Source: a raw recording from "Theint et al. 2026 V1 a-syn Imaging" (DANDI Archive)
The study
Thy1-jRGECO1a mice were injected in primary visual cortex (V1) with alpha-synuclein pre-formed fibrils, which seed aggregates, or a control solution, then imaged awake through a cranial window over the following months, as a model related to Lewy body dementia.

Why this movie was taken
It is one of many recordings collected to compare spontaneous and visually evoked activity, and was not chosen for what it shows. The mouse is awake and head-fixed, 5 months after injection; which injection it got is not stated. Two-photon imaging, upper layers of V1. Left: jRGECO1a fluorescence, brighter when neurons and their processes fire; it does not report aggregates. Right: same field, dF/F above each pixel's 30th percentile, 0% black to +60% white; faint flickering grain is photon noise. By protocol, gratings in one of 8 directions were shown to the opposite eye for 1 s, with 3 s of gray between; onset times and directions are not in the file. An excerpt of 59.6 s, 150 frames about 0.4 s apart, each averaging 4 raw frames (10 Hz). Pixels 1.1 µm. Rigidly aligned; motion in depth and bleaching uncorrected.

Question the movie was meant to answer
How does cortical alpha-synuclein pathology affect neuronal activity in V1, here during visual stimulation?

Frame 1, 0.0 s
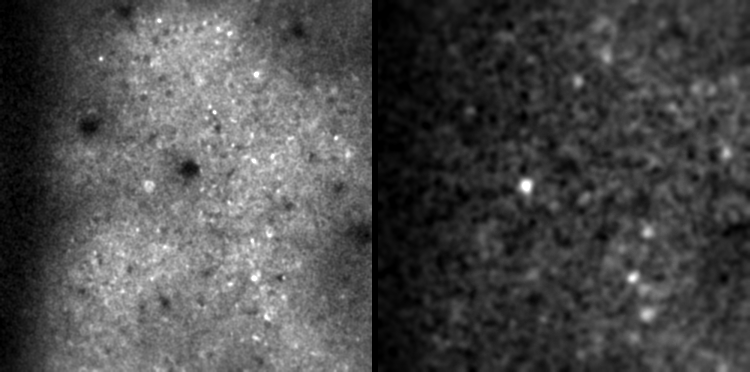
Pyramidal neurons in the upper layers of V1 sit in a dense felt of dendrites and axons, and both carry jRGECO1a, which brightens when spikes let calcium in. In healthy mouse V1, thalamic and local cortical input drives sparse subsets of these cells, many tuned to a grating's direction, while inhibitory interneurons limit how many fire; running and arousal also change their gain. Misfolded alpha-synuclein seeded by fibrils recruits the neuron's own protein, normally concentrated at presynaptic terminals, so it could disturb transmitter release, excitability or inhibition. The recording asks whether such pathology alters this firing, but this animal's injection is not stated and aggregates are invisible here.

At this moment a few cells are strongly active on top of a raised neuropil. One cell close to a blood vessel, which is dark because it lacks indicator, is near the top of the dF/F scale, and several others are clearly raised, some of them clustered across the field from it. Their rounded, roughly 10–15 µm profiles fit cell bodies. The surrounding neuropil averages about 11% above baseline across the field, so many axons and dendrites probably share drive now, although few cell bodies fire strongly. The tiny bright specks in raw fluorescence mostly have no dF/F counterpart; they are probably indicator accumulated in lysosomes, reported for Thy1-jRGECO1a lines (PMC6181368), rather than firing cells. A single frame cannot separate a grating response from spontaneous firing.

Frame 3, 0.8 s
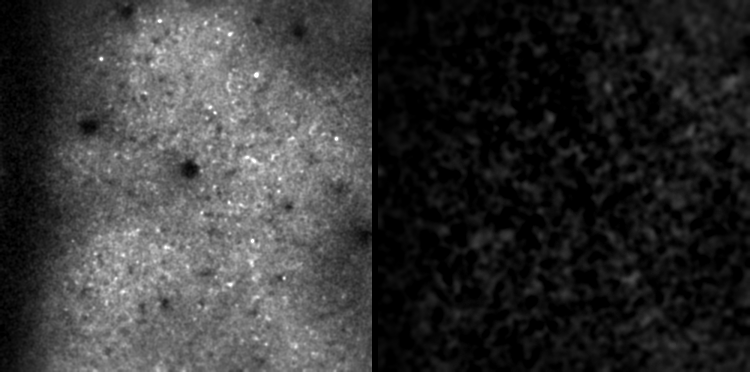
The active ensemble falls quiet within 0.8 s, and its cells do not switch off together. The neuron beside the vessel dims by 0.4 s and is lost in the noise by 0.8 s. One cell of the distant cluster is still strong at 0.4 s, while its neighbours have already faded, and only a trace remains at the end. This staggering suggests that each cell's last spikes came at a slightly different time. With firing stopped, pumps and exchangers clear calcium and jRGECO1a releases it; in V1 of Thy1-jRGECO1a mice the signal halves in only about 0.11–0.18 s (PMC6181368). The cell that stays strong at 0.4 s was therefore probably still spiking after the first frame.

The neuropil falls with them, from about 11% above baseline to about 3%, mostly by 0.4 s. Shared synaptic and axonal activity probably waned: vessels and lysosome-like specks stay in place and equally sharp, so the tissue has not left the focal plane. The end of a grating response or of a spontaneous burst would both fit.

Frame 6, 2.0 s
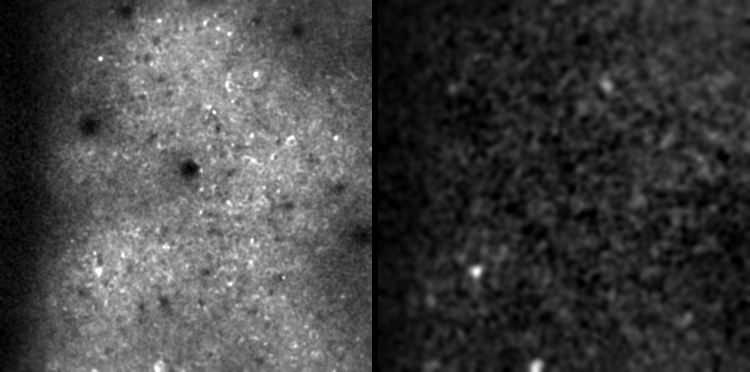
The quiet spell ends as a new sparse group of neurons becomes active, and its members join at different times. One cell brightens at 1.2 s, before any clear diffuse rise, and is back near baseline by 1.6 s, as expected of a brief burst. By then a nearby cell is strongly active and stays so at 2.0 s, while another at the field's edge is still climbing. Continued spiking probably sustains these two, because the first cell shows how quickly the indicator falls once a burst ends. Two other cells flare at 1.6 s and have largely faded by 2.0 s.

The neuropil rises across much of the field between 1.2 and 1.6 s, from about 4% to nearly 9% above baseline, then eases slightly. Shared synaptic drive or arousal could explain this; the specks and vessels show no change of focal plane. The lull lasted only about a second, shorter than the 3 s gray period, so the two active episodes are unlikely both to be direct responses to grating onset; one may be spontaneous, arousal-linked or an offset response.

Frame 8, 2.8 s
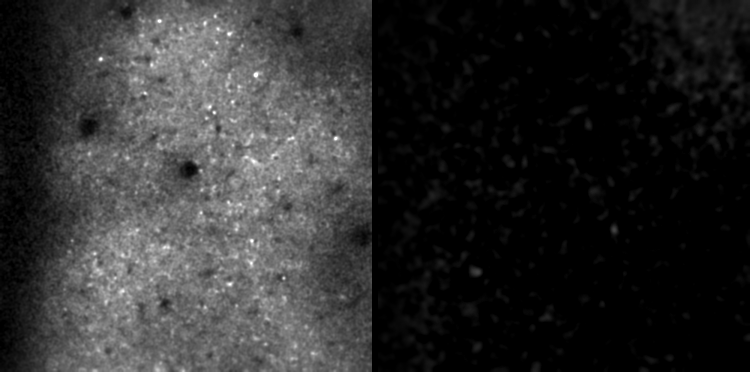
The active group first grows and then falls silent almost all at once, as if a shared drive had been withdrawn. By 2.4 s the edge neuron is still strong and the other sustained cell has eased a little. Several more cells have risen, including one with a faint process that lies in the imaging plane. It is probably a pyramidal neuron with a basal or oblique dendrite, because apical dendrites mostly run toward the pia, across this plane.

By 2.8 s almost all cells and neuropil have dropped to or near baseline, the neuropil from nearly 9% above it to under 1%, and only two sites and one corner keep a weak residue. Half-decay times of 0.11–0.18 s in Thy1-jRGECO1a mice (PMC6181368) let most of a signal disappear within one 0.4 s step, so an abrupt end to firing can explain this. Rings seen in raw fluorescence at 2.4 s dim because they were active cell bodies with indicator kept out of the nucleus. Vessels and lysosome-like specks remain equally bright and sharp, so this looks like a genuine trough in activity rather than tissue moving out of focus. Withdrawal of excitation at a stimulus change, or a wave of inhibition, could produce it.

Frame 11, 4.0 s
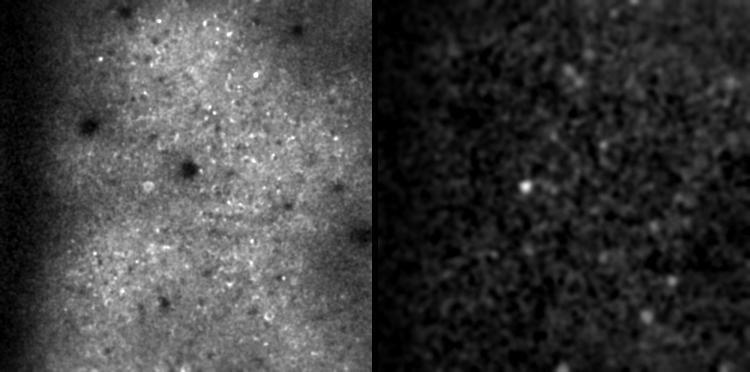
The network switches back on after a pause of less than a second, and one of its first members is a neuron that was active at the start. Cells and neuropil stay at or below baseline through 3.2 s and then rise together within one frame, neuropil reaching about 9% above baseline by 3.6 s. Vessels and lysosome-like specks stay sharp and equally bright throughout, so both the gap and the return probably reflect real changes in shared synaptic drive.

The neuron beside the central vessel, strong at 0.0 s, is again near the top of the scale at 3.6 and 4.0 s, outlining a ring in raw fluorescence, as expected when indicator is largely kept out of the nucleus. Its silence between these episodes, while other cells fired around 2 s, shows that different neurons take part at different moments. A second compact source halves between 3.6 and 4.0 s, whereas two rounded cells farther away become clearer. With neuropil easing only modestly, this turnover looks like asynchronous firing. The vessel neuron's return after roughly 4 s matches the stimulus cycle, but a single repeat cannot establish grating drive.

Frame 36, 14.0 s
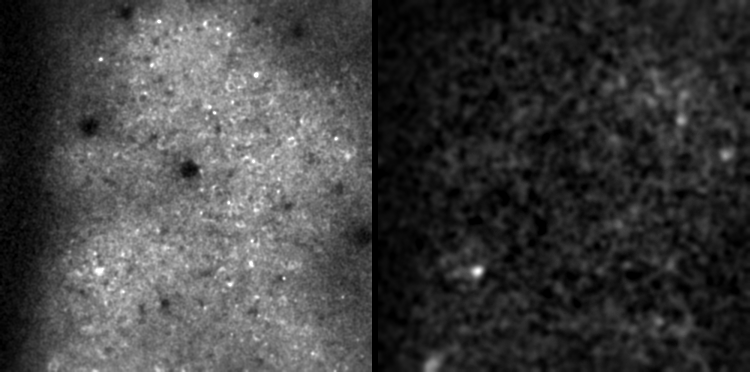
The network has settled into a rhythm: neuropil and a sparse group of cells rise together near 6, 10 and 14 s, as they did near 2 s. The cell strong at 1.6–2.4 s fires again at 5.6–6.4, 9.6 and 14.0 s, each time reaching about 50% dF/F while neuropil is raised and falling silent between. That spacing fits the 4 s stimulus cycle, so grating drive is likely, though onset times are unknown. Gratings evoke neuropil responses in mouse V1 that are more reliable than those of adjacent cells (PMC5519560), which fits this shared rise. Deep troughs near 5.2, 8.0 and 11.2 s separate the episodes, with specks and vessels unchanged, so they are probably real lulls.

Other neurons depart from this pattern. The ring-shaped neuron beside the central vessel stays active to 4.8 s, rises weakly at 12.0 s and is near baseline by 14.0 s, so it favours the opposite part of the cycle. At 12.8 s, while neuropil is low, two edge neurons burst; one drops at 13.2 s and rises again at 13.6–14.0 s, suggesting separate bursts rather than slow indicator decay. Another lower-edge cell is raised at both 10.4 and 14.0 s.

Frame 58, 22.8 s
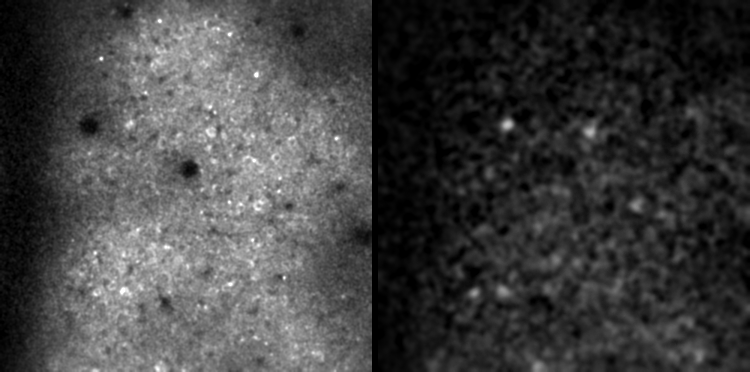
The network keeps its 4 s rhythm but varies in strength, and it passes through its most coordinated recruitment seen so far. Neuropil peaks at 17.2 and again at 20.8 s. About 17 cell-sized sources stand out at 17.2 s, and about 21 at 20.8 s, when several scattered cells jump together from 20.4 s. Shared synaptic drive, from a grating or a change in arousal, could explain this. The neuron beside the central vessel joins both peaks, and another strong participant declines stepwise through 21.6 s, longer than indicator decay alone predicts, so it probably keeps spiking at a falling rate. A lower-edge neuron bursts from 21.2 to 22.0 s.

Between these peaks, cells and neuropil fall to or near baseline at 16.4 and 19.2 s. An edge pair strong at 18.8 s nearly vanishes, yet a cell in the distant cluster stays raised at 19.2 s while its surroundings are dark. Specks and vessels are unchanged, so these troughs are probably real.

An upper-field cell, moderate at 21.6–22.0 s, is strong at 22.4 s while neuropil is falling, and mostly gone by 22.8 s as two others appear. This turnover fits asynchronous bursts within a shared rhythm.

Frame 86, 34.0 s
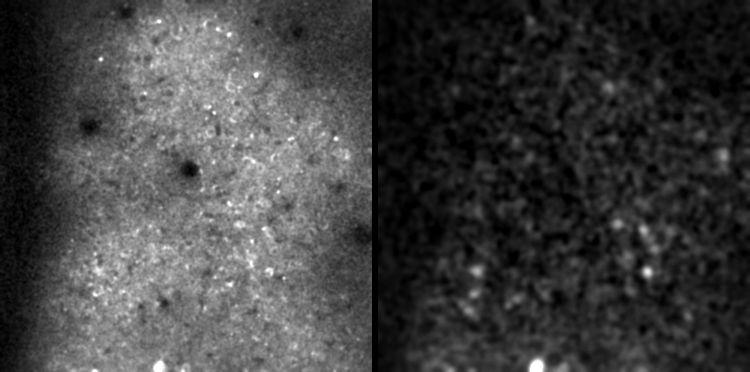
The network is still sparse, but three neurons in turn reach the top of the dF/F scale, each with little matching rise in neuropil. A cell in the distant cluster is intense from 28.0 to 28.8 s, one farther up the field peaks at 30.4 s, and a lower-edge neuron, quiet at 32.8 s, is strong from 33.2 s and near the top of the scale at 34.0 s. Strong cell-specific bursts fit best. The edge neuron also burst near 2, 12.8 and 21.2–22.0 s, so it is repeatedly active. A preferred grating, spontaneous bursting or altered excitability could all drive it.

In the distant cluster, two neighbouring neurons take turns. The one strong at 28 s is strong again at 31.6 and 32.4 s and fades by 32.8 s; the other, moderately raised at 30.4 s, becomes strong at 34.0 s, when a few cells around it also brighten. This supports cell-specific firing rather than shared drive alone.

The rhythmic neuron keeps rising near 26, 30 and 34 s, more weakly than before. At 31.2 s an upper-field cell brightens sharply while neuropil is at baseline, so the low field marks a lull in shared activity rather than lost focus.

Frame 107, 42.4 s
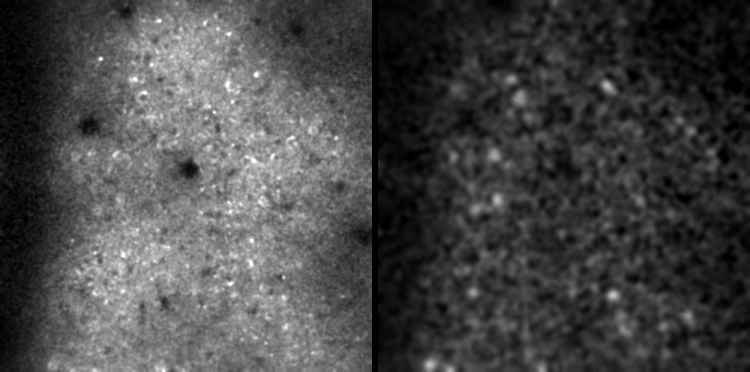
The network ends the interval with another coordinated but sparse group active, after two deep lulls. The lower-edge cell that burst at 34.0 s holds through 34.4 s and is back at baseline by 35.2 s, so its burst was transient; it is only weakly raised at 42.4 s. Nearly every cell and the neuropil are at baseline at 35.6 s. Neuropil then climbs to a peak at 38.0 s, where the rhythmic neuron fires strongly again, before sinking to another trough at 39.6 s.

At 40.0 s the upper field is recovering while the lower half is still dark. Lysosome-like specks keep their brightness in both halves, so shared synaptic drive probably returns to part of the patch first. The neuron beside the central vessel stands out at 40.0 s, as it did at 0 and 4 s, and declines gradually, which suggests further spikes because the indicator itself falls faster.

Two single cells burst at 41.2 and 41.6 s and are largely gone one frame later, compatible with brief bursts and fast decay. By 42.4 s neuropil is high and several scattered cells are raised together. The rings in raw fluorescence are their indicator-filled cytoplasm brightening. Grating or arousal drive could explain this.

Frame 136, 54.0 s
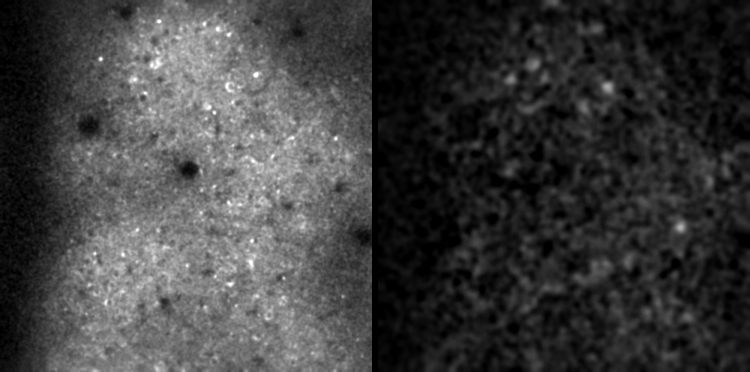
The network is again sparse, with activity now mostly in an upper-field cluster, and its total is lower than at 42.4 s. One neuron there is raised at 42.4, 46.0, 50.0 and again at 53.6–54.0 s, so it returns about every 4 s along with the neuropil. Grating drive is likely, though onset times are unknown.

Between those peaks a different set takes over. At 44.4–44.8 s about 16 cell-sized sources stand out, among them the neuron beside the central vessel and one in the distant cluster that stays near the top of the scale to 45.2 s, probably by continued spiking.

A lower-edge neuron, not the one that burst at 34.0 s, is intense at 50.0 and 50.4 s, then falls to noise by 50.8 s with every other cell and the neuropil. The fall is within reach of jRGECO1a's fast decay, and specks and vessels are unchanged, so firing probably stopped across the patch.

Two neurons stand out at 51.6 s while neuropil is still low; both are strong at 52.4 s, one saturating the scale, and both fall by more than half by 52.8 s, as expected after short bursts. Neuropil then rises first around the upper cluster at 53.6 s and evenly by 54.0 s, so local synaptic drive probably leads there.

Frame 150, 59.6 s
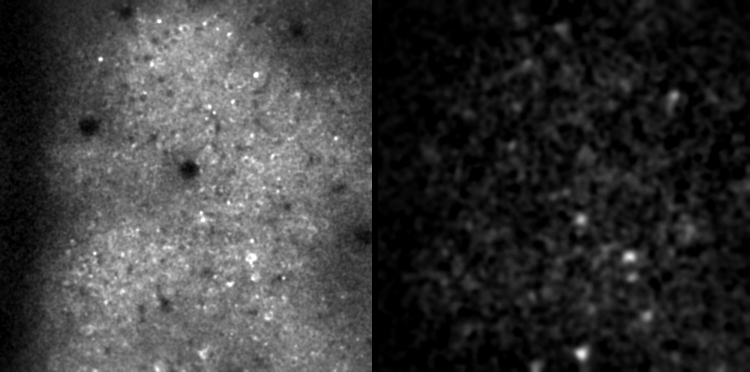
The network closes the recording sparsely active, with the strongest firing now in lower-field neurons rather than the upper cluster. By 59.6 s a lower-edge neuron and one of a pair of neighbours in the distant cluster have each jumped to about 50% dF/F within one frame, while the other member of the pair and a further cluster cell are moderately raised. Neuropil rises only modestly, so cell-specific bursts fit best, perhaps on shared drive.

Cells and neuropil fall to near baseline at 55.6 s, then mainly the lower half recovers, with about a dozen cell-sized sources by 56.4 s, and drops again by 56.8 s. A briefer, shallower dip at 58.4 s is followed by a field-wide neuropil rise at 58.8 s. Specks and vessels stay sharp through these changes, so they are probably real swings in shared activity.

An upper-cluster neuron raised at 54.0 s rises again at 57.6 s, before the neuropil, and strengthens by 58.0 s, alongside the neuron that has risen near every fourth second. These repeats make grating drive likely without proving it. Such recurring firing looks plausible for V1, but without injection identity or stimulus times, this animal cannot show whether alpha-synuclein altered it.

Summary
Layer 2/3-type V1 neurons receive thalamic and local drive, inhibition limits how many fire, and jRGECO1a reports the resulting calcium. Throughout, cell-body activity stayed sparse: changing small sets rose over modest neuropil, with no sustained field-wide volley. Many scattered cells joined together at 17.2, 20.8 and 44.4–44.8 s; single cells reached the top of the scale at 28.0–28.8, 30.4, 33.6–34.4, 50.4 and 52.4 s.

The patch as a whole beats about every 4 s. One neuron rises near 2, 6, 10 and 14 s and on through 58 s, with varying strength, and the neuropil rises with it; 4 s is the strongest period in the field's fluorescence. Two recordings of this mouse before a black screen lack that peak, so grating drive is likely, although onsets are unknown. About half of the 141 cell-sized sources carry the rhythm beyond chance, in two main groups roughly half a cycle apart.

Cells and neuropil also fell together repeatedly (2.8, 16.4, 19.2, 35.6, 50.8–51.2 s). Vessels and lysosome-like specks kept their sharpness and brightness, so these are probably real troughs rather than depth movement. jRGECO1a's half-decay of 0.11–0.18 s in Thy1 lines (PMC6181368) is fast enough for such falls.

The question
Not at all for the effect of alpha-synuclein; partly for the activity itself. Five months after an unstated injection, this patch of V1 keeps sparse, cell-specific firing (0.0, 14.0, 42.4, 59.6 s) and probably still follows the gratings, in its neuropil and many of its cells. Nothing looks like silence or seizure-like synchrony, but subtler changes in rate, tuning or correlation cannot be judged. In somatosensory cortex nine months after striatal fibrils, layer 2/3 cells fired more and were more synchronous during whisking (PMC8643497); whether V1 shares this cannot be read here. With no aggregate label, known control animal or pre-injection session, neither normal nor altered activity can be tied to pathology. Small depth movements cannot be excluded. Many mice, compared blind with stimulus times, are needed.

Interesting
1. The rhythmic neuron rises on almost every cycle, but unequally (roughly 25–55% dF/F). It may be broadly tuned, or respond to any grating onset, with direction, arousal or movement setting the size. The rhythm is clear; its cause is only probable. Sort responses by direction and running speed, and add blank trials.

2. A second group fires roughly half a cycle away from the rhythmic neuron. The cell beside the central vessel shows it best (0.0, 3.6–4.8, 12.0, 16.8–17.2, 20.8, 28.4, 32.4, 40.0 and 44.4 s), and two cells of the distant cluster active at both 0.0 and 59.6 s fit it too. One group may follow grating onset and the other the offset or gray period; which is which is unknown. Confidence is good for the timing, low for the cause. Align traces to onset and vary grating duration.

3. A second neuron about 25 µm from the rhythmic one rises more weakly and selectively (about 22.8, 34.0, 42.4 and 49.6 s). Neighbours may share drive but differ in tuning: mouse V1 mixes preferences, with only weak clustering over about 40 µm (PMC4974656). Confidence is moderate, since neuropil contaminates it. Test with neuropil subtraction and repeated directions.

